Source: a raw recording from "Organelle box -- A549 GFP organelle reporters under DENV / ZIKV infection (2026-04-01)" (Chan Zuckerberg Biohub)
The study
Live A549 human lung adenocarcinoma cells, each well carrying one GFP-tagged organelle marker (SEC61B, TOMM20, EEA1 or CLTA), were imaged every 6 h on a spinning-disk confocal, uninfected or after adding Dengue or Zika virus, with two replicate wells per condition.

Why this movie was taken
It is one of 17 Zika fields with the SEC61B marker (wells A5, A6), part of a systematic collection and not chosen for what it shows. It is from well A6. Left: GFP-SEC61B, marking endoplasmic reticulum, as a maximum projection that may not span the cells' whole depth, shown with gamma 0.7 and fixed contrast; the brightest parts can saturate. Right: label-free phase, one plane, computed from brightfield. Scale 0.352 µm per pixel. Only 4 frames, at 0, 6, 12 and 18 h after the first; filming began a few hours after virus was added, exact delay and dose not given. No channel reports which cells are infected. Cells can move, divide or detach unseen between frames. Bleaching, drift and focus are uncorrected. Fields of one well may overlap and are not independent replicates.

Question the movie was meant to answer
Do endoplasmic reticulum organisation, cell shape or cell number change over 18 h in a Zika-exposed well, and how does this compare with uninfected and Dengue wells?

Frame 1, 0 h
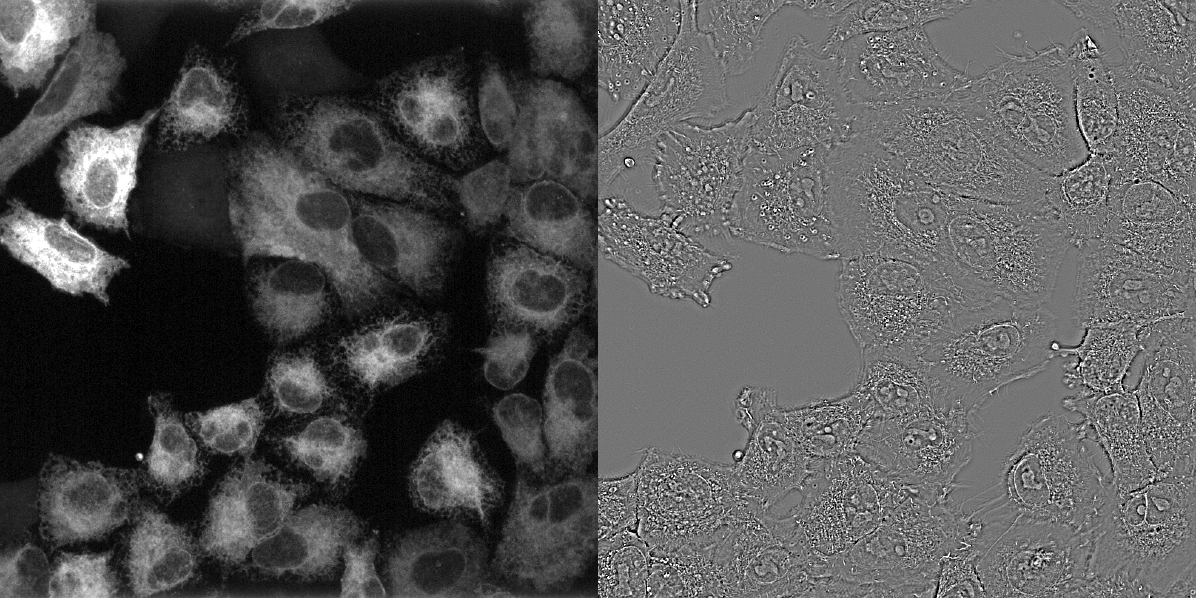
These A549 lung epithelial cells carry an endoplasmic reticulum (ER) that runs unbroken from the nuclear envelope through dense perinuclear membrane to a fine tubular network at the cell edge. SEC61B is a tail-anchored subunit of the Sec61 translocon, the channel that threads new secretory and membrane proteins into the ER, so the GFP tag outlines this membrane system. Zika depends on the same organelle: from other work, its polyprotein is made and inserted at the ER, its RNA is copied in pockets pushed into ER membrane, and new particles bud into the lumen. The experiment asks whether that use visibly reorganises the ER, or alters cell shape or number.

A few hours after virus addition, the ER looks ordinary. Many cells show a nuclear rim, a graded perinuclear mass and, where the cytoplasm is thin, separate peripheral tubules; none holds a compact bright ER clump. A few nuclei are already lobed or paired, as in uninfected fields of the same study. Phase shows mostly flat, attached cells with clear nuclei and nucleoli, granular cytoplasm and ruffled edges beside open substrate they could still spread into. SEC61B level differs greatly between neighbours, and a few well-spread cells are almost unlabelled; this probably reflects uneven tag expression, so brightness cannot identify infected cells. Any early infection is not distinguishable here.

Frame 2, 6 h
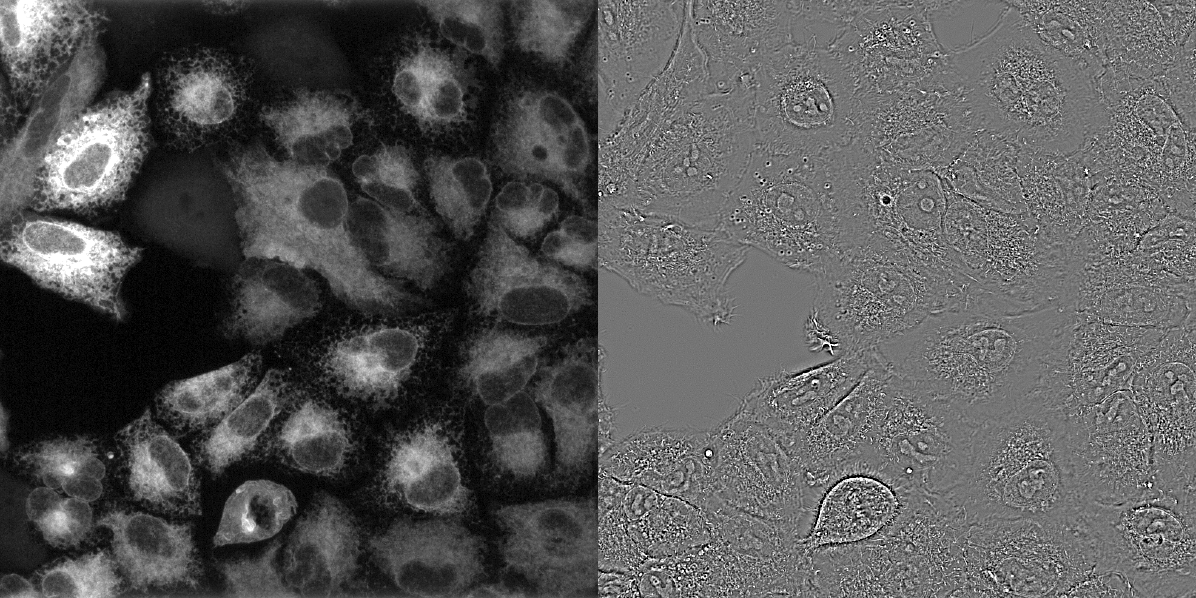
The cells have spread and moved into free substrate, and the ER has extended with them. Phase shows gaps between cells narrowing or closing, and the large opening shrinks by roughly 40% as cells along its lower border advance. In the two strongly labelled cells beside it, SEC61B at 0 h formed a compact mass almost to the edge; now it grades from a bright nuclear rim and perinuclear mass into an open peripheral mesh. Thinning cytoplasm probably makes tubules easier to resolve, with ER drawn outward along microtubules. The dark holes could be ordinary mesh spaces, organelles or early vacuoles; Zika can vacuolate cells in other work [PMC6971992], but this marker cannot decide.

Two neighbours at the lower left now gather ER into bright clumps beside lobed nuclei, each clump about three times as intense as the ER around it; no cell had one at 0 h. In other work, Zika clusters ER into replication compartments [PMC10754076], but stress could also condense it and nothing here reports infection.

One cell lower in the field is teardrop-shaped and strongly outlined in phase. It has no visible nuclear rim, and SEC61B lies in patches beside a dark, ER-poor region. Mitotic entry, when the envelope merges into the ER and membrane is kept off the chromosomes, fits best; injury or detachment remains possible. Elsewhere the ER shows no collapse, and spreading explains most of the change.

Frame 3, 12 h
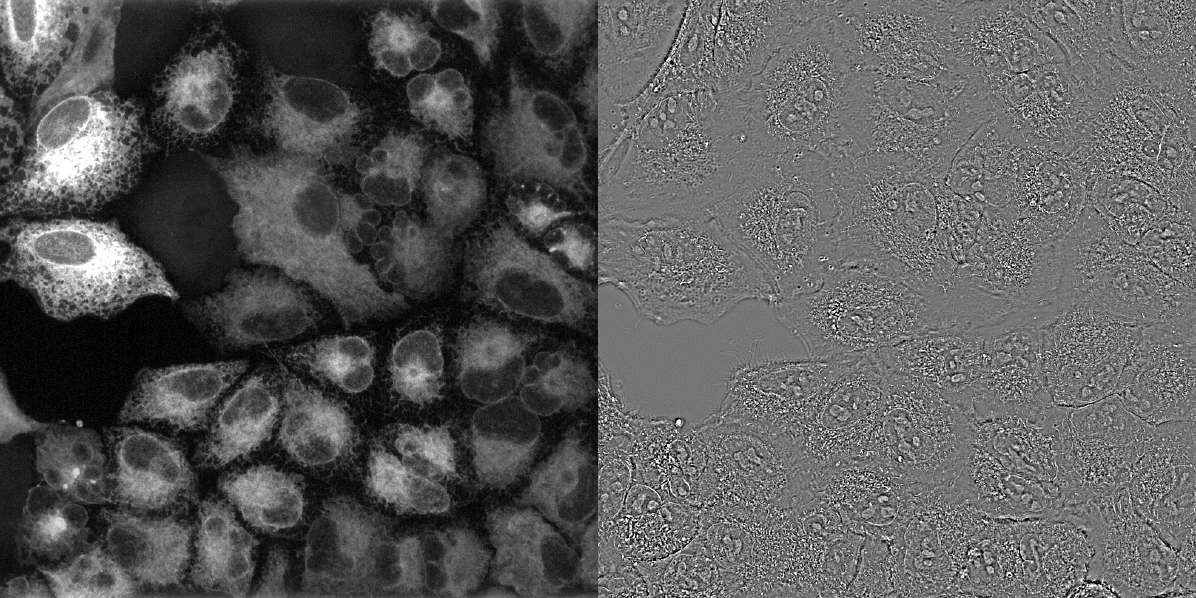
The layer gains cells while continuing to close its opening, so division now probably matters as much as spreading. Where one large cell sat in the centre at 6 h, two smaller cells with separate perinuclear ER now lie side by side, and another cell below them has become two with facing nuclei; both are probably daughter pairs, though division went unseen. The teardrop cell is gone; flat cells with a nuclear rim and graded ER occupy its place, which favours mitotic rounding over injury without proving it.

The clearest ER change is in two neighbours near the right edge. At 6 h they were already separate, with lobed nuclei and graded ER; now each has a bright perinuclear mass plus smaller spots and strands, while the rest of its ER has thinned. Since no new division is needed to explain the pair, redistribution of existing membrane is likelier. In other work, Zika gathers ER from several sites into one perinuclear compartment [PMC10754076], but stress could also condense it. The lower-left pair keeps its clumps.

Several cells enclose multiple SEC61B-rimmed compartments, most strikingly a cluster of small ones beside the large central cell. Phase shows no obvious clear vacuoles there, so lobed nuclei or micronuclei after faulty mitosis seem likelier than ER-lined vacuoles, but no DNA marker tests this. Uninfected fields show similar lobing, so it does not mark infection. Most cells keep an ordinary perinuclear-to-peripheral network.

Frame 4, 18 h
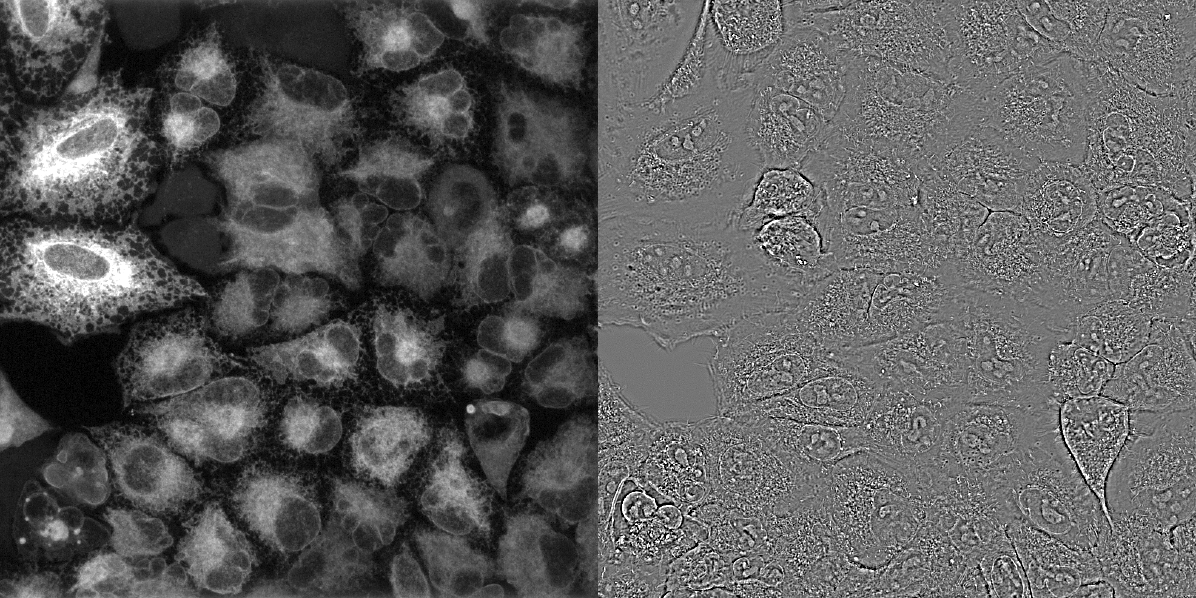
Two processes now stand out: cells are still dividing, and the ER of a few has condensed further. The almost unlabelled cell between the two strongly labelled cells has become two rounded, sharply outlined cells in phase, probably fresh daughters. Below and above them, single cells have given way to paired cells, each with its own perinuclear ER. The large central cell now shows two facing nuclei, from division or binucleation. The opening is about half its 12 h area.

In the two right-edge neighbours, the scattered bright spots and strands are gone and each holds one compact perinuclear mass of about 60 µm², nearly four times as intense as the sparse ER around it. This resembles the convergence of ER clusters into a main replication compartment described for Zika [PMC10754076], though no marker here shows virus. At the lower left, one cell keeps bright clumps around rounded nuclear compartments; its neighbour has lost its main clump and most of its ER mesh, and may be failing.

Many other cells hold a graded ER mass in the hollow of a lobed nucleus. Zika can bend nuclei around gathered ER [PMC8699624], but uninfected fields look similar, so crowding or faulty mitosis explains these as well. The strongly labelled cells have more and wider peripheral ER holes, perhaps from further thinning, high tag expression or vacuolation.

A tapered cell at the right, outlined in phase and without a clear nuclear rim, resembles the 6 h teardrop; mitotic entry fits, but stress is possible. There is no widespread cell loss or ER collapse.

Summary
The ER of these A549 cells is one continuous membrane system, from nuclear envelope to peripheral tubules, where secretory proteins enter through Sec61 and where, from other work, Zika makes its proteins and copies its RNA. At 0 h it was ordinary, though a few nuclei were already lobed. By 6 h cells had spread into open substrate and extended a peripheral ER mesh, while two lower-left neighbours had gathered ER into bright clumps. By 12 h the layer was filling through spreading and probably division, and two right-edge neighbours had begun to condense their ER. By 18 h each of these held one compact perinuclear mass amid sparse ER, the almost unlabelled cell had become two probable daughters, and the opening had fallen from about 4,600 to 800 µm². Lobed nuclei with graded ER in their hollow became common, and strongly labelled cells developed wider peripheral holes from 6 h onward. Most cells kept an intact network and stayed attached, so any infection present had not caused widespread cell loss.

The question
Partly. Most ER, shape and number changes here also occur without virus. In the two uninfected fields examined, cells likewise spread, divided and filled gaps, and lobed nuclei beside central ER became common. Cell number in this field rose from roughly 40 to 55 by eye, counting cells cut by the border. What differs is the compact bright clump: in about four cells here, ER condensed to three or more times the intensity of the ER around it. No cell away from the border reached that level in either uninfected field at any time. Two other Zika fields, one from each well, gained more such clumps by 18 h, often with scattered spots, and the one Dengue field examined had them in most cells at 12 and 18 h. This fits the ER-derived replication compartments described for both viruses [PMC10754076, PMC8699624]. The contrast rests on a few fields, mitotic or dying cells can also show bright ER, and no channel identifies infected cells, so it associates clumping with virus wells without proving that these cells are infected.

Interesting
1. ER clumping affects neighbouring cells together: the lower-left pair from 6 h and the right-edge pair from 12 h. In the right-edge pair, separate spots and strands at 12 h gave way to one mass of about 60 µm² per cell at 18 h, as if clusters converged. They may be sisters inheriting infection, neighbours infected locally, or stressed cells. Kinship is a guess; imaging every 10 minutes with an infection reporter, then staining for double-stranded RNA and viral envelope protein, would test this.

2. Lobed nuclei with ER in their hollow look like published Zika-bent nuclei but are also common in uninfected fields, so they cannot serve as an infection score here. They could come from crowding, faulty mitosis or an unstable reporter line. DNA and centrosome markers with blinded scoring would separate these.

3. Peripheral ER holes enlarge in the strongest SEC61B expressors, including a third cell at the field corner, without obvious matching clear vacuoles in phase. High tag expression may alter the ER, or brightness may simply reveal holes between spread sheets and tubules or left by organelles. Titrating expression in uninfected cells, with lysosome, lipid-droplet and luminal-ER markers, would test this.

